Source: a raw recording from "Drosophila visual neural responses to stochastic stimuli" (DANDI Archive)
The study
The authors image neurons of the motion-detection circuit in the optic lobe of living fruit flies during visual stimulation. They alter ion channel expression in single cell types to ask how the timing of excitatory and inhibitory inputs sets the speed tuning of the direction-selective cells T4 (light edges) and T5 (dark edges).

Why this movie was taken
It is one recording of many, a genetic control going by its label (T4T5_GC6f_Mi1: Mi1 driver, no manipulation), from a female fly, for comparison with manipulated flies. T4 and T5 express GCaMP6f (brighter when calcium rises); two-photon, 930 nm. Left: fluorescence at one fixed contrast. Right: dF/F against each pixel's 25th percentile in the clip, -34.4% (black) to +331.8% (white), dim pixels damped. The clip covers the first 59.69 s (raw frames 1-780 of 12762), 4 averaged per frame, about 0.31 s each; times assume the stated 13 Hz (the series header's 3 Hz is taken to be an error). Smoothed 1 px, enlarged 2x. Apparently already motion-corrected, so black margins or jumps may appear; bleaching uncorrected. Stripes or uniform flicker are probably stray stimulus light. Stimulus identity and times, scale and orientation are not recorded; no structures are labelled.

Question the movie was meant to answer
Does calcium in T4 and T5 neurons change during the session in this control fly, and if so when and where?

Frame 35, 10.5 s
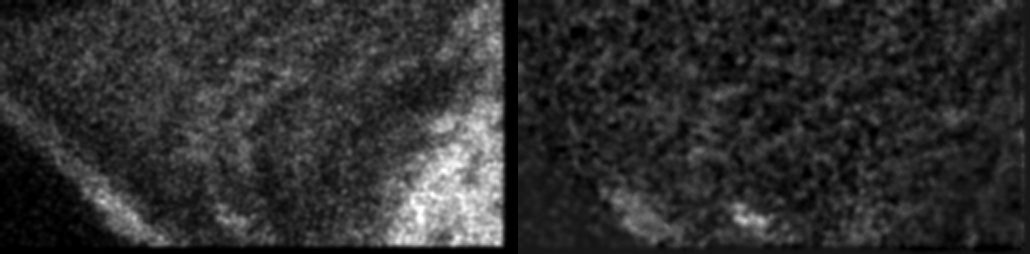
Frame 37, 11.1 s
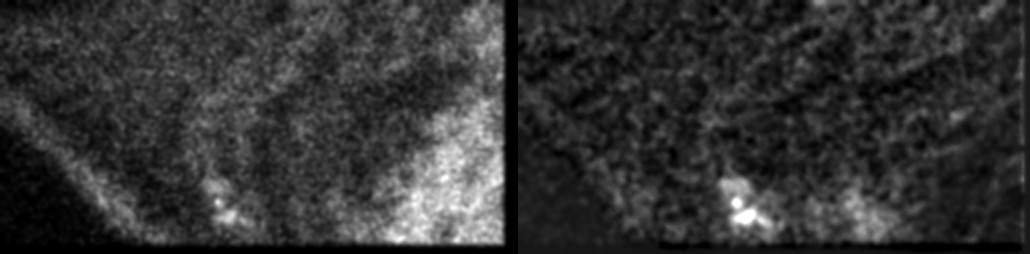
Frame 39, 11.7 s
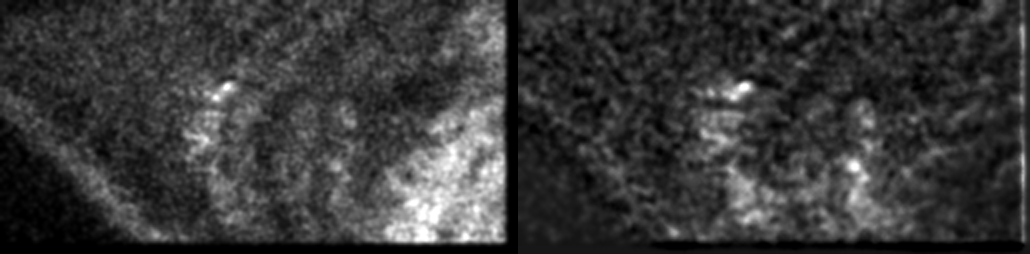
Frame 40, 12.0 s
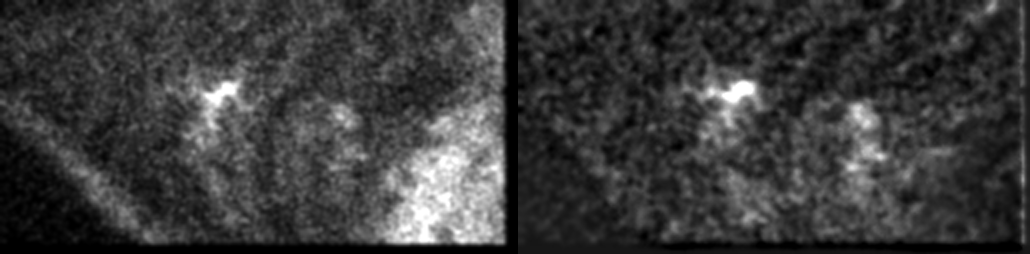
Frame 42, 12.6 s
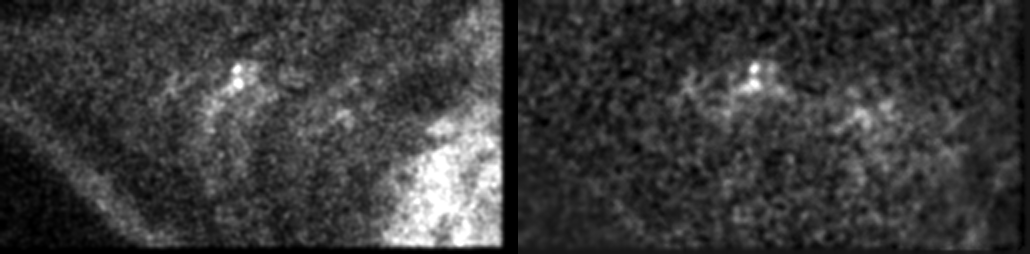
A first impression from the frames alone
Interleaved layers alternate between episodes: outer pair together, then the strip between them. Frames: at 11.7-12.6 s two separated strips are active and the territory between them is nearly quiet. At 34.2-34.8 s the strip between them dominates, with weaker signal toward the oblique band. Known: lobula plate layers 1 and 2 carry opposite horizontal directions and 3 and 4 opposite vertical ones. Inference: if the strips are successive layers, the outer pair would be 1+3 or 2+4, a diagonal motion vector, and the middle strip would belong to the opposite diagonal. The diffuse second-episode signal nearer the band could then be the missing fourth layer. The notes propose a layer switch but not this alternating combination, which makes a specific four-layer prediction.

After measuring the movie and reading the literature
Different motion layers light up on successive sweeps
In one living fly's motion centre, two separated strips of cells brightened most during one slow brightening of the screen and the strip between them during the next, probably because strips prefer different motion directions, but a strict every-other-strip pairing was not shown in this fly.

What could not be tested comes first: the stimulus directions are not stored, no layer marker exists, and the excerpt holds two complete episodes and the start of a third. The cause of the pairing is therefore inferred.

T4 cells report moving light edges; their axons end in one of four lobula plate layers according to preferred direction (PMC7069908). The view fits this: an oblique band (probable medulla layer 10), chiasm-like fibres, strips, and cell bodies at right.

The observation holds in this one fly. In 9 of 9 row blocks both outer strips beat the middle strip in episode 1, and the middle beats both in episode 2, with or without stray-light subtraction. Means were 138 and 132 falling to 62 and 21 outside, and 57 rising to 168 in the middle; quiet windows stayed below 10. The middle is not nearly quiet, though: it reaches 41% of the left strip in episode 1. The left strip also responds in both episodes.

Tissue-free pixels brighten slowly at frames 28-48 and 104-125 and dim in between. Strips respond only during brightening and are swept bottom to top in episode 1, as light edges would do. Layer-specific T4 signalling is the best reading, about 85%.

The added claim, alternating 1+3 and 2+4 layers for opposite diagonals, meets contrary evidence. Baseline peaks suggest four strips (9, 9, 9 and 7 of 9 blocks), making the outer pair first and fourth. The second strip, the proposed missing layer, is unselective in 8 of 9. No row of 9 shows the full alternating run. Episode 2 does not reverse the sweep. Episode 3 repeats the lower right strip but not its upper part.

One result favours the first reader: in the Slo-RNAi fly rec_15983211 the full run occurs in 8 of 14 row blocks, and the sweep reverses between episodes. That fly is manipulated, moves more, and the threshold was chosen afterwards. I put strict alternation in the main movie at about 20%. One control shows no switch; the other three do not resolve layers or were not analysed.

Four-frame averaging and smoothing blur timing and strip edges but cannot create opposite preferences in neighbouring strips. One plane could hide a layer.

Nearest known work is PMC5047565, where diagonal motion recruits the regions of both component directions; PMC8769539 and PMC12488493 add off-cardinal tuning. The source paper could not be opened. What remains new is at most one slice's strip pairing.

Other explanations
1. Strict 1+3 / 2+4 alternation. For: rec_15983211 contains the full alternating run in 8/14 rows. In the main movie A, B and C alternate in 9/9 rows, and if A and A2 belong to one layer, or one outer layer lies silent or out of view, the pairing could still hold. Against: 0/9 rows of the main movie show four alternating runs starting at the band side; A2, the candidate fourth layer, prefers ep1 or neither (ep2 larger in 2/9). About 20%.
2. Outer pair is layers 1+4 because the effective direction is oblique, or cells are tuned off cardinal (PMC8769539, PMC12488493). For: four baseline strips. Against: fourth strip faint (7/9), no marker. About 40%, inferred.
3. Exactly opposite diagonals in the two episodes. For: the band fires first in ep1 and last in ep2. Against: ep2 sweep in B is nearly flat and not reversed, whereas rec_15983211 reverses (about -3 to +3 frames/100 px). About 20%; it overlaps with rival 1.
4. Retinal position rather than direction. For: A and C may look at slightly different columns. Against: A, B, C share row-wise timing in ep1, so the edge reached B, which responded weakly. About 10%.
5. Stray light, movement or display artefact. Against: same 9/9 count without subtraction, and transient strip-shaped signals. Under 3%.

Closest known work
- PMC5047565 (opened), nearest: T4/T5 terminals form a four-direction map, and 45-degree diagonal gratings activate parts of both component directions' regions plus diagonal-only regions. Same: two regions coactive for one direction. Differs: gratings, known directions, GCaMP5, no test of alternate-layer pairing.
- PMC8769539 (opened): GCaMP6f in T4/T5 terminals, ON/OFF edges in eight directions; layers A and B each span over 120 degrees; adjacent layers oppositely tuned. Differs: unit-level tuning, known directions.
- PMC7069908 (opened): review; one direction per layer, T4 for ON edges, T5 for OFF edges. PMC3830704 was unavailable.
- PMC12488493 (opened): T4 preferred directions depart from cardinal away from the eye centre; no layer-pair imaging.
- PMC5737883 (opened): layer-3 T4/T5 dendrite imaging; method only.
Left as new: at most this slice's particular strip pairing, of unknown direction.

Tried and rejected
- Stray light: corner trace ramps, strips are transient; the count is unchanged without subtraction.
- Movement: registered and repeated. A first script failed on a library argument.
- Four-layer alternation in this fly: tested by row-wise run order, 0/9. The same test gives 8/14 in rec_15983211, so it can find alternation; its threshold of 25 units is low and residual movement there reaches 10 px, so this is a lead.
- Ep3 as a full repeat of ep1: lower C matches, upper C does not.
- Dark-edge (T5) test of pairing: dimming responses in this fly within noise except B, z 2.4 in the second, while rec_15983211 and rec_15982219 show dark responses.
- Layer numbering from chiasm or somata: searched, not settled; polarity left open.
- Averaging and excerpting: four raw frames per movie frame (0.31 s) limits claims of simultaneity, and smoothing mixes signal between neighbouring strips, but neither could put opposite preference in B and C. The 60 s excerpt leaves only two complete episodes, so consistency of pairing is untestable here. A single optical plane can hide a layer.

